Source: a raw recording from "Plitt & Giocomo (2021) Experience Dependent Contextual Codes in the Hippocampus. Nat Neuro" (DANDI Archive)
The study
Head-fixed mice run along virtual-reality linear tracks whose appearance can be blended between two extremes (morph 0 and morph 1), while hippocampal CA1 is imaged by two-photon microscopy through an implanted cannula. 'Rare morph' mice train largely on the extremes; 'frequent morph' mice see all morphs equally often.

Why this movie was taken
It is one of many recordings collected to compare CA1 activity across positions, morphs and training histories; it was not chosen for its content. Awake male mouse F1 (CaMKII-cre, frequent morph group); excitatory neurons of the pyramidal cell layer express GCaMP6f, brighter as calcium rises with firing. Left: fluorescence. Right: same field, rise above each pixel's median in this clip divided by local noise; fine speckle is noise. 140 frames, 0-44.95 s, about 0.32 s apart (5 raw frames averaged, then smoothed over neighbours, so fast events are blurred); rigidly aligned; fixed contrast; no scale. Lap 21 (morph 0.75) ends at 0.6 s; lap 22 (0.25) 2.8-23.8 s; lap 23 (1) from 26.1 s. Rewards 16.6 and 32.8 s; licking 9.8-20.5 and 31.4-37.4 s. The track and mouse are not shown.

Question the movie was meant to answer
Which parts of the field change in fluorescence, when, and how does this relate to track position, morph, running and reward?

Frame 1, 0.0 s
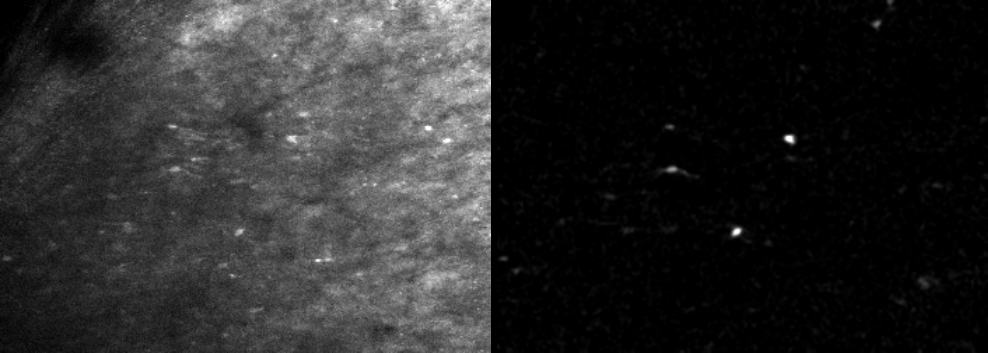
The excitatory neurons here are mostly CA1 pyramidal cells, packed in a thin layer and reporting their firing through GCaMP6f: spikes, especially bursts, open voltage-gated calcium channels, and the indicator brightens, then fades over hundreds of milliseconds. In other work, many such cells act as place cells, driven by CA3 and entorhinal input to fire in restricted stretches of a track, so each position recruits only a small subset. Blending the track's appearance tests whether this map changes gradually or switches, and how training history shapes that. The coming laps, at morphs 0.25 and 1, offer one comparison, although reward and licking also vary.

Right now the mouse is finishing lap 21 (morph 0.75), and the population is sparsely active. Two compact bodies, probably somata, stand far above their own medians, while most of the field stays near baseline. A weaker, elongated source continues into a thin tapering process, suggesting calcium in a cell body and an attached neurite, or in a dendrite lying in the plane. Several spots bright in raw fluorescence show no matching rise, so brightness alone may reflect high indicator expression or steady calcium. The active cells may be coding the track's end, but a single frame cannot separate position from running state or chance firing.

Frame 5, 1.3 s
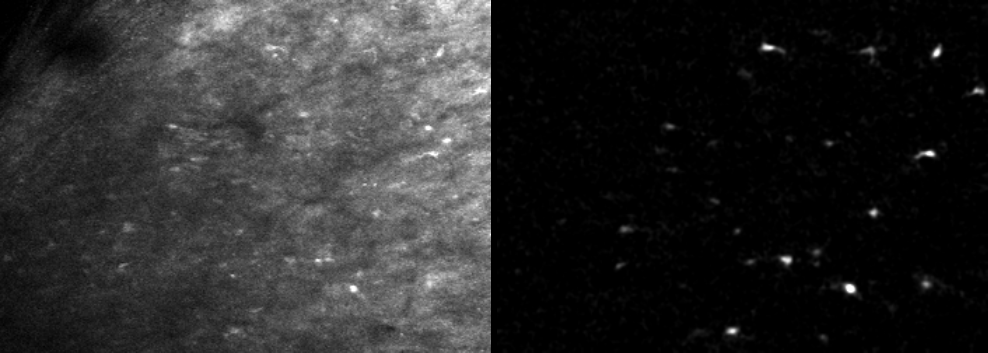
CA1 swaps one small active group for a larger one as the mouse leaves lap 21. The two strongly active somata hold their calcium to about the lap's end at 0.6 s, then fade, the upper one sooner, and both are nearly at baseline by 1.3 s. The elongated source also dims. That is probably firing stopping while calcium is pumped out and GCaMP6f unbinds it, with the smoothing stretching the decay.

Meanwhile roughly ten scattered sources rise, one faintly by 0.6 s and most by 1.0 s, and several strengthen by 1.3 s. Some have short curved processes, as expected of somata with proximal dendrites. Separate cells rising as others fall, with steadily bright spots staying in place, argues against a whole-field focus shift.

The recruited cells may respond to the track's end or the between-lap period. A sharp-wave ripple is less likely: ripples belong mainly to quiet immobility (PMC13400744), whereas the mouse's recorded speed averages about 29 cm/s here, although a brief stop within that average cannot be excluded. Repetition after lap 22 would favour a lap-end code.

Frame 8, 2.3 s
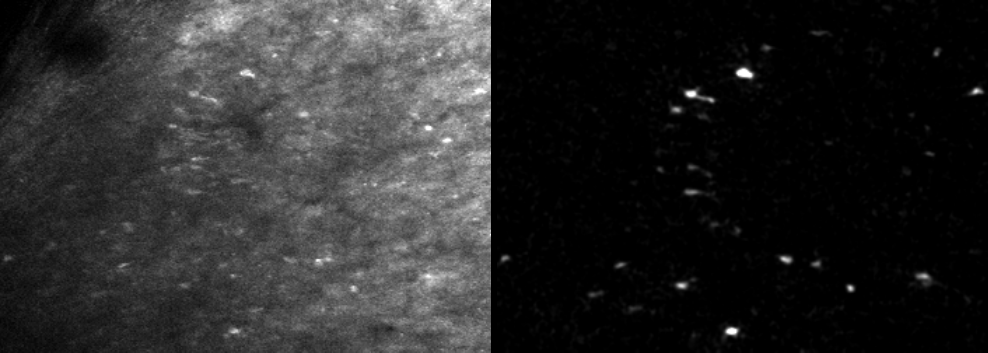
CA1 keeps turning over its active set between laps, with the cells recruited around the lap's end giving way to a new group. Several somata that were strong at 1.3 s fade over the next second, including one with a curved process near the top. Close to it, another soma climbs from barely visible to its strongest by 1.9-2.3 s, probably through repeated spikes or a burst. A cell with a thin process rises over the same period, as do several weaker elongated sources lined up below it. These could be separate cells with similarly oriented dendrites or branches of one neuron; their shared timing cannot decide.

The cell near the bottom stays bright, suggesting continued firing or slow decay after a large burst. Staggered rises over about a second argue against a single ripple, which usually lasts about 100 ms, and the mouse is recorded as running, at about 29 cm/s and then 44 cm/s, so repeated ripples are unlikely too. Lap 22 has not started, so these cells may track the between-lap period, running or anticipation of the next lap.

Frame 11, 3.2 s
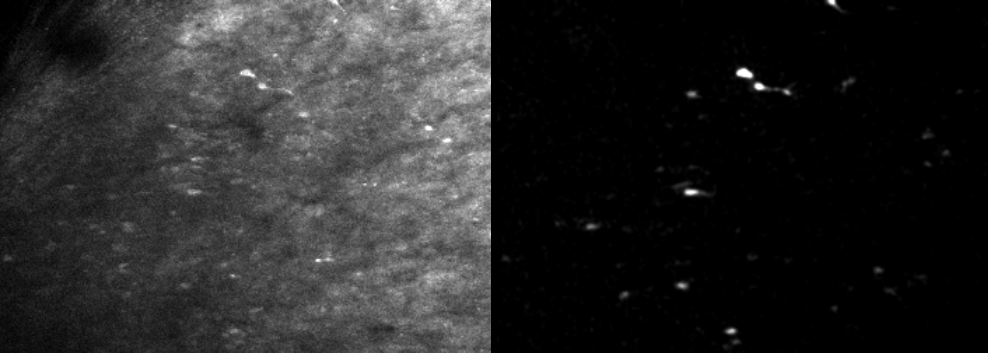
CA1 hands activity to a smaller group as lap 22 begins at 2.8 s. Most of the between-lap cells fade, while a neuron beside the persistently bright upper soma becomes clear at 2.9 s and strengthens by 3.2 s. Its soma rises together with a thin process that seems to fork at its far end, probably a dendrite invaded by back-propagating spikes. Another cell with a process, at the field's upper edge, is faint by 2.6 s and strong by 2.9 s. Both could be start-of-track place cells, or the scene appearing could drive them. Running onset is a weak candidate, since the recorded speed was already high between laps; temporal smoothing blurs their order around lap onset. Lap 23's start offers a test.

Within the column of elongated sources, one brightens sharply by 2.6 s and stays high as its neighbours fade, which favours separate cells over branches of one neuron. In the fading cell above them, the process dims before the soma, perhaps because thin dendrites clear calcium faster, or because their weaker signal reaches the noise sooner.

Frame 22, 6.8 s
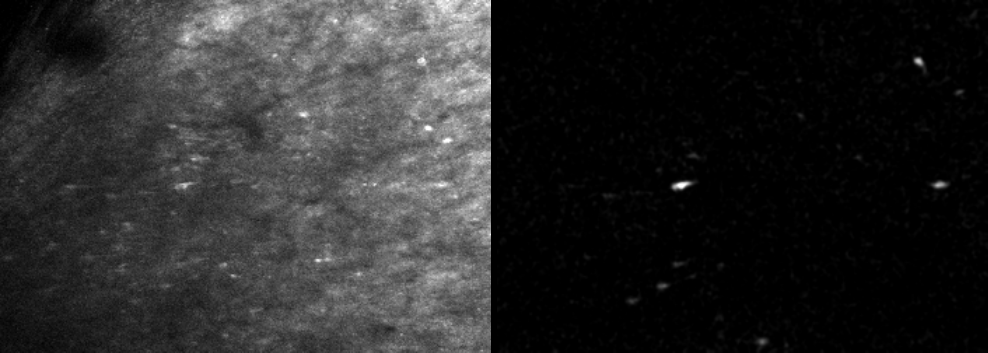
CA1 narrows to a few cells in early lap 22, some firing for seconds. The two upper neurons and the cell at the field's edge, active around lap onset, drop out: the edge cell is almost gone by 3.9 s, while the pair fades over about two seconds, with the forked process again dimming before its soma. Their brief activity fits start-of-track fields.

In the column, one elongated cell fades as the neighbour touching it climbs from faint to strong by 3.9 s. Both are visible then, changing in opposite directions, which strengthens the case for separate cells and argues against a tissue shift. The neighbour stays bright to 6.8 s, far longer than GCaMP6f's usual decay, so it probably keeps spiking. The mouse is recorded as moving at about 26 cm/s and then faster, passing 53 cm at 4 s and 102 cm at 6 s, so this would be a broad field and not a slow crossing of a narrow one.

A cell lower down is active from 3.9 to about 6.1 s, one near the right edge from about 5.2 s, and another rises sharply by 6.8 s. The last shows a filled soma with a thin process leaving it, as expected of a pyramidal cell during a burst. This staggered recruitment suits a place sequence, but within one lap position and elapsed time remain inseparable.

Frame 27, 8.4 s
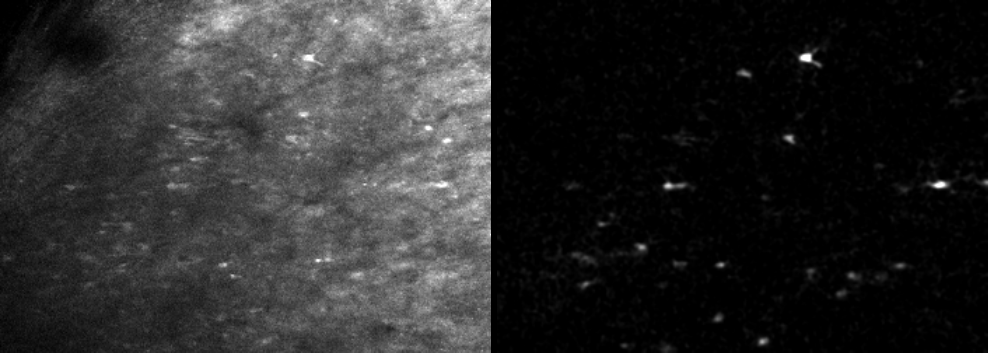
CA1 shifts from a few long-firing cells to a broader active group, well before licking begins at 9.8 s. The soma that rose at 6.8 s fades from 7.1 s and is nearly at baseline by 7.8 s, so its firing was brief. The cell near the right edge dips, then brightens again from 7.8 s with thin processes now visible, so it probably fired a fresh burst strong enough to raise dendritic calcium.

Near the top, a soma appears at 7.4 s, then dims as one touching it climbs steeply from 8.1 to 8.4 s, with several branching processes. In the column, the long-active cell fades after 7.8 s and a source overlapping its end takes over. Both look like handovers between neighbours, consistent with CA1 place cells being intermixed regardless of field location.

About ten weaker sources join lower down, mostly at 8.4 s. The record puts the mouse near 190 cm and slowing, from about 40 cm/s over the previous two seconds to 16 cm/s over the next two. Such near-synchrony could therefore mean slowing, a newly reached position or, if the mouse briefly stopped, a ripple; whether they persist will help separate these.

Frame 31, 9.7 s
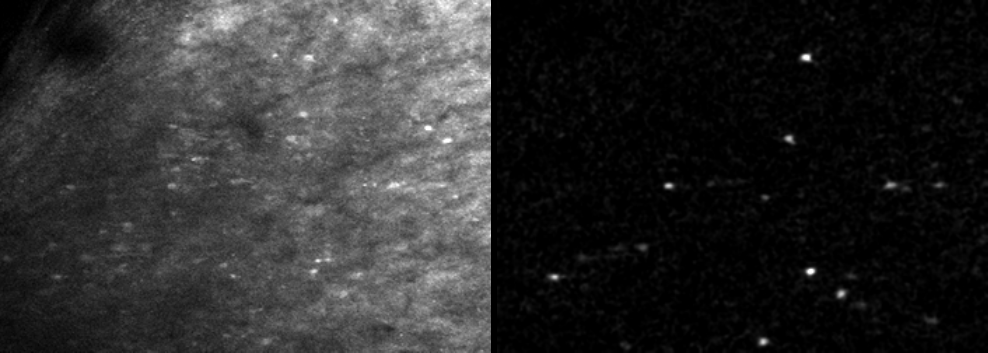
CA1 sheds most of the weak sources recruited together at 8.4 s, while a few cells keep or renew their activity up to the moment before licking starts at 9.8 s. Most of that group is near baseline by 9.1-9.4 s, as a brief shared burst followed by GCaMP6f decay would give. Two lower somata persist, one of them stronger than at 8.4 s, so a single ripple does not easily explain the whole group; position or slowing remains possible.

A lower-right neuron barely visible at 8.4 s jumps by 8.7 s, with processes radiating from its soma, probably a burst whose spikes back-propagated into proximal dendrites. Those processes are lost by 9.7 s while the soma stays bright. The upper branched neuron does the same, consistent with faster clearance in thin dendrites or their signal falling into noise.

Recruitment stays staggered: a mid-field cell peaks near 9.1 s, a lower-left soma near 9.4 s, and as the right-edge cell wanes, an elongated neighbour appears at 9.7 s. These rises precede licking, so recorded licks did not trigger them, though anticipation could contribute.

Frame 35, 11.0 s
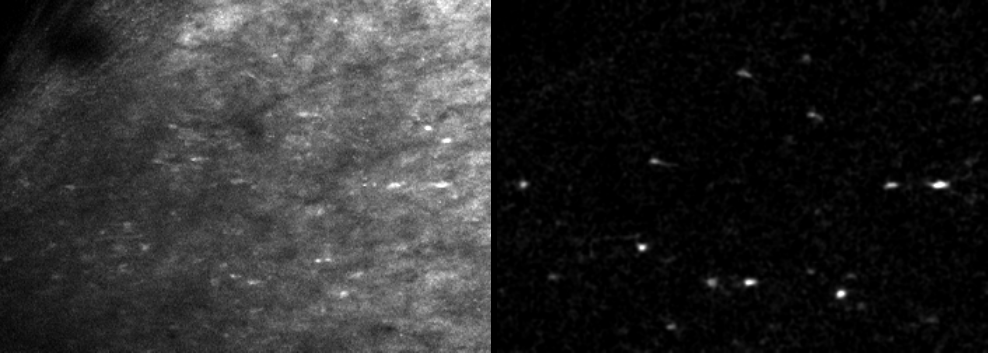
CA1 keeps replacing cells one by one as licking begins at 9.8 s, with no visible field-wide synchronous burst. Reward comes only at 16.6 s, so these licks are probably anticipatory, and none of this activity can be a response to reward.

The bottom soma and the lower-left soma fade quickly, while the upper soma holds until 10.3 s and is nearly gone by 11.0 s. Of two elongated cells near the right edge, the inner one jumps by 10.0 s with short processes visible, probably a burst invading proximal dendrites, then wanes; the outer climbs more slowly and overtakes it by 11.0 s. Two adjacent lower somata also exchange dominance by 10.0 s.

Other cells join at different times: a far-left cell by 10.3 s, a column cell with a thin process by 10.7 s, and a lower mid-field pair from 10.7 s. Such staggering fits advancing position better than a single lick-onset response, though slowing or rising expectation could still contribute. Some risers were already faintly active at 9.7 s, so licking probably did not start them.

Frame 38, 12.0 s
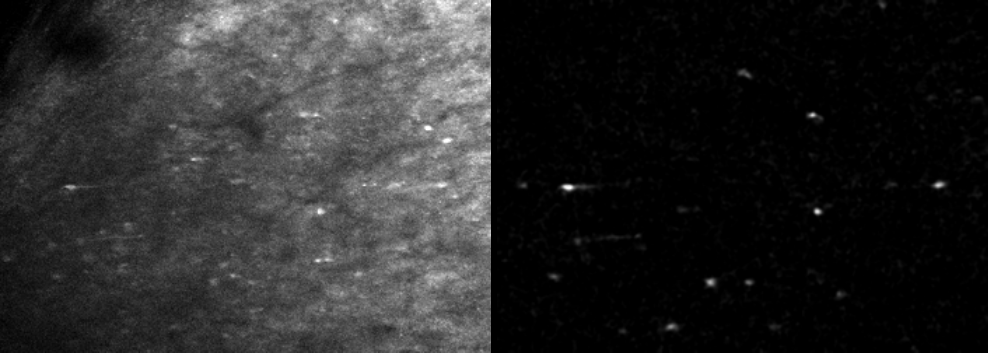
CA1 keeps swapping active cells while the mouse licks, still more than four seconds before reward. A far-left pyramidal cell goes from nothing clear at 11.0 s to strong by 11.6 s and holds, and its calcium signal runs along a long thin process. That is probably a burst back-propagating into a dendrite that lies in the plane. A compact mid-field soma rises over the same 0.6 s, and the upper cell near it strengthens by 11.3 s. Meanwhile the column cell with a process, two lower somata and the right-edge pair fade at different rates. In the lower mid-field pair, the left cell holds as its partner wanes.

A second thin process ends beside one of the fading somata, yet stays lit after that soma is nearly gone. It therefore probably belongs to another neuron, perhaps the faint swelling at its far end or a soma out of plane.

Losses match and then exceed gains, with about fifteen active sources at 11.0 s and ten at 12.0 s, so continued licking does not raise population activity, and turnover still fits changing position.

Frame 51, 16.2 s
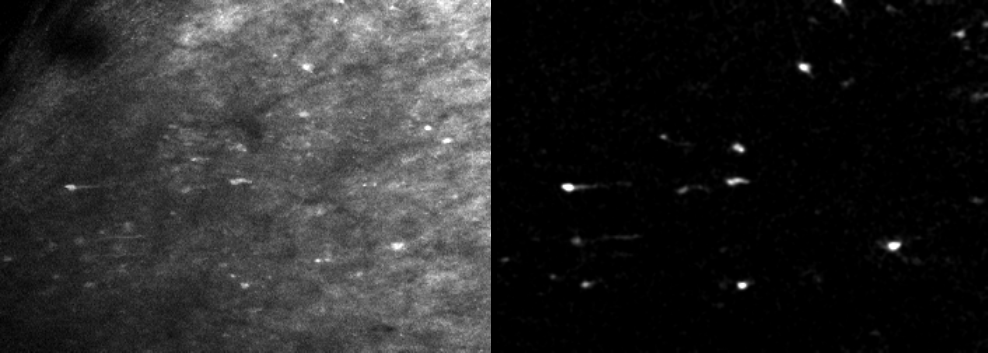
CA1 continues to turn over as the licking mouse nears reward, with several pyramidal cells strengthening just before delivery at 16.6 s. Most cells lit at 12.0 s fade by 12.6 s. A cell at the upper edge dominates from 13.3 to 14.2 s, then wanes, and weak sources flicker across the field. An upper soma with a short process turns on by 14.2 s and holds, while two neighbours peak near 14.9 s and decline.

By 16.2 s, a lower-right soma and a mid-field pair have climbed steeply. Both were already faint at 15.5 s, so reward did not start their rise; they may code this position, slowing or expected reward, as reward-associated cells do in other work.

The far-left cell stays bright throughout, but its process dims by 14.2 s and relights at 16.2 s, suggesting renewed bursting rather than slow decay. The separate thin process below it also returns, together with its end swelling, supporting the earlier guess that they belong to one neuron.

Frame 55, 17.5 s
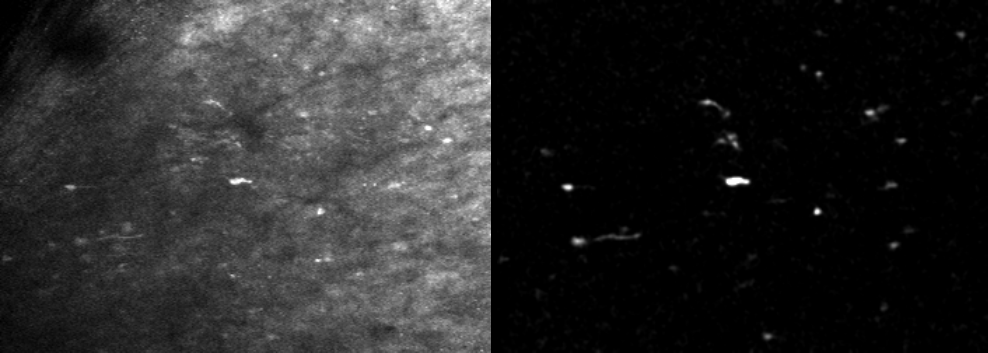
CA1 reorganizes around reward delivery at 16.6 s without a visible population-wide burst. The lower-right soma peaks by 16.5 s and then fades steadily, as do the upper soma and the bottom one, so these cells fired mainly on the approach and reward did not sustain them. In the mid-field pair, the upper cell wanes while the elongated one strengthens from before reward and stays very bright to 17.5 s, probably through continued spiking.

A second, weaker set rises after reward: a curved process, perhaps a dendrite, emerges faintly at 16.8 s, and an upper-right cell at 17.1 s. The mouse is recorded as nearly stopped, averaging 3 cm/s and moving only from about 365 to 378 cm between 16 and 18 s, so reward, drinking or the stop itself could drive them better than passage through new places. A compact mid-field source that is strong by 17.5 s was already faint before reward, a warning against reading timing as cause; it is the soma that fired at 11.6 s, about 100 cm earlier on the track, so reward is not its only trigger.

The far-left cell dims as the thin process below it and its end swelling brighten together to 16.8 s, further evidence that these two belong to one neuron, separate from that cell.

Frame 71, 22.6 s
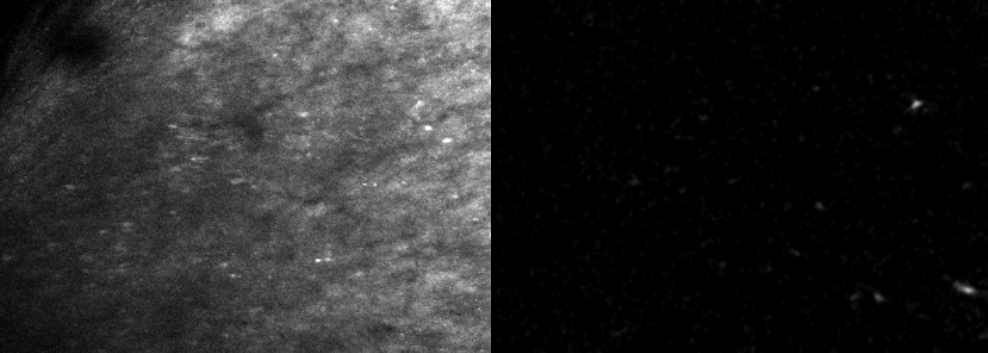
CA1 turnover slows after reward, then a related set is briefly re-recruited as licking ends. The elongated mid-field cell stays very bright to 19.1 s and is fading by 20.0 s. The far-left cell, the thin process with its swelling and the curved process dim over the same stretch, with few new recruits, one of them a second, thinner curved process further right that appears at 18.1 s, 1.5 s after reward. The record has the mouse standing at about 377 cm from 18 to 20 s, so its persistent and thinning activity belongs to a stop.

By 21.0 s, just after licking stops at 20.5 s, roughly ten or more scattered sources are lit. Many are returning: the strong upper soma is the one that fired from 14 to 17 s on the approach to reward, and the far-left cell, a mid-field cell and the compact source were also active around reward. A few, including a mid-field soma, are new. Awake reactivation of recently used cells is one possibility; the other is resumed running past the same place, since speed averages 21 cm/s from 20 to 22 s and the upper soma's rise at 20.4 s falls inside that window. Most fade by 21.7 s, but one soma holds and a column cell strengthens, so a single shared burst is not the whole account. By 22.6 s a different sparse set near the right edge is active, perhaps coding the approach to the lap's end.

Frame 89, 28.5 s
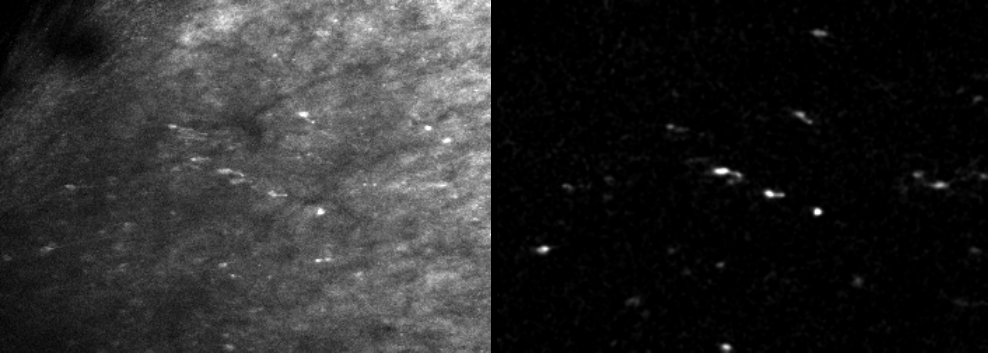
CA1 empties to a few lower-right cells and one upper-right soma at the end of lap 22 (23.8 s), then rebuilds a different active set before and after lap 23 (morph 1) begins at 26.1 s. At 24.6 s only weak scattered sources follow the lap's end, and the cells that followed lap 21's end are absent, so this offers little support for a strong, repeatable lap-end response.

By 25.5 s a lower mid-field soma, several column cells and an upper-edge cell are clear. The edge cell is nearly gone by 26.5 s; it is the one that dominated from 13.3 to 14.2 s in mid-lap 22, so firing here, before the track begins, weakens a purely spatial account. The edge and upper neurons that marked lap 22's start stay silent, so they are not start-of-track cells for every lap. The lower soma fades across lap onset as a column cell peaks near 26.5 s, with calcium in a thin aligned process, probably a back-propagated burst.

An elongated mid-field cell, the one sustained through lap 22's reward stop at 378 cm, strengthens by 27.5 s, then dims as a touching neighbour becomes strong by 28.5 s; a nearby compact source stays in place, so tissue shift is unlikely. About ten sources light within about half a second around 28.1-28.5 s, near 60-80 cm and at about 40 cm/s. This is without licking or reward and not at running onset, so it fits early-track fields.

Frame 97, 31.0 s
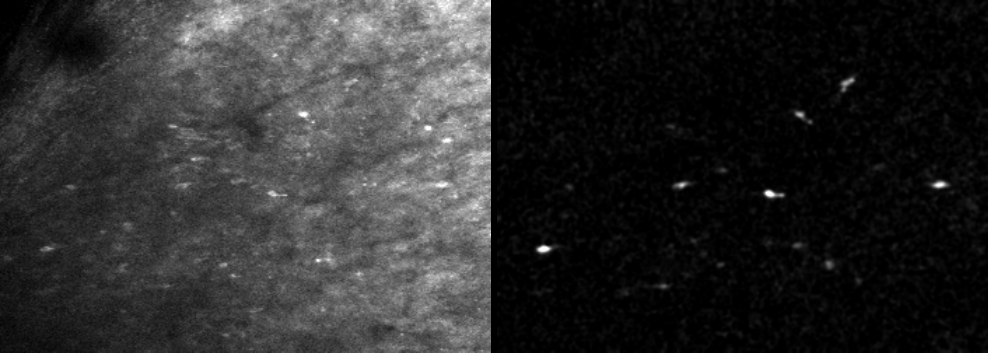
CA1 keeps exchanging active cells as the mouse runs through lap 23, while several neurons fire again rather than once. The bright elongated mid-field cell and the compact source near it fade from 28.8 s, and the bottom soma is nearly gone by 29.4 s. As they fall, a column cell emerges at 29.4 s, is strong at 29.8-30.1 s, then wanes.

This column cell is the one that fired for seconds early in lap 22, and the bright right-edge cell also fired in that lap. The column cell now fires from about 120 to 215 cm, inside the stretch it covered before (about 45-200 cm), and the right-edge cell's two bouts overlap from about 65 cm onward. Two cells recurring at overlapping positions in laps of different morph is the best sign of place coding so far, though the fields are broad.

The cell with the short process dims until 30.1 s, then surges by 30.7 s with soma and process together, probably a fresh burst invading the proximal dendrite. An upper cell and a far-left soma, a different one from the far-left cell of lap 22, recover over the same interval. Shared input or a brief synchronous event could explain this, but the column cell dims meanwhile and the right-edge cell stays bright, so a whole-field focus change is unlikely.

An upper-right cell is faint at 30.7 s and clear by 31.0 s. All these rises precede licking (31.4 s) and reward (32.8 s), though anticipation could contribute.

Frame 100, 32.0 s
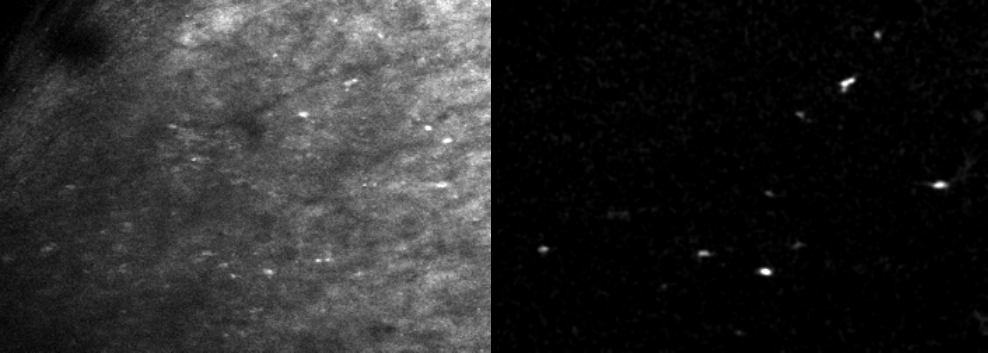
CA1 replaces most of its active set as the mouse starts licking at 31.4 s, more than a second before reward. The mid-field cell with the short process, the far-left soma and the upper cell, which rose together by 30.7 s, now fade together, with the mid-field process becoming faint before its soma. Their shared rise and fall fits one brief burst of common input followed by GCaMP6f decay, though passing the same position would look similar.

Two lower somata, not clear at 31.0 s, appear at 31.4 s. One climbs steeply to 31.7 s and holds; the other peaks then and slips slightly. Their rise coincides with lick onset, but smoothing hides which came first, so position or reward expectation could drive them. A small source near the top follows.

The upper-right cell strengthens and holds. It also fired from about 14 to 16 s in lap 22, again during licking just before reward, but then beyond 300 cm and now before 230 cm. That hints at coding the approach to reward, although its weak firing between laps at 25.5 s shows it is not exclusive. The right-edge cell stays bright with a thin process newly clear, probably renewed bursting. No population-wide rise accompanies licking, as in lap 22.

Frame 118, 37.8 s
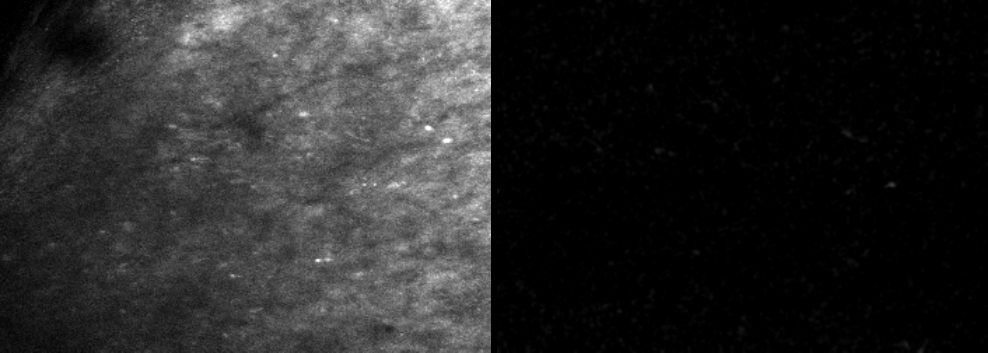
CA1 falls nearly silent while the mouse stands at lap 23's reward site instead of bursting. The two lower somata have faded by 33.0 s, while the upper-right and right-edge cells hold, then collapse by 34.0 s, so reward (32.8 s) did not sustain their firing. The upper cell with a short process, only faint at 32.0 s, fires again, is strong at 33.0 s and wanes slowly.

A smaller relay follows: the compact mid-field source is bright at 34.0 s and gone by 34.9 s, a branched upper cell peaks at 33.3 s and again near 35.2 s, and a curved process, probably a dendrite, appears at 34.6 s and peaks at 35.6-35.9 s. It is the thinner curved process that appeared 1.5 s after lap 22's reward. It now appears 1.8 s after reward, although the rewarded positions differ by about 120 cm, as do CA1 cells that fire relative to reward in other work (PMC12229899); one repeat is only a hint. The compact source has also fired far from reward, at 11.6 and 28.5 s, so its return says little.

By 37.8 s almost nothing remains, while steadily bright spots stay sharp, arguing against defocus. The mouse's recorded position stays near 259 cm from 34 to 36 s and is only 265 cm at 38 s, and place cells fire less in immobility even inside their fields (PMC13400744), so lost running drive is the likely cause. Licking stopped at 37.4 s, with no re-recruitment yet.

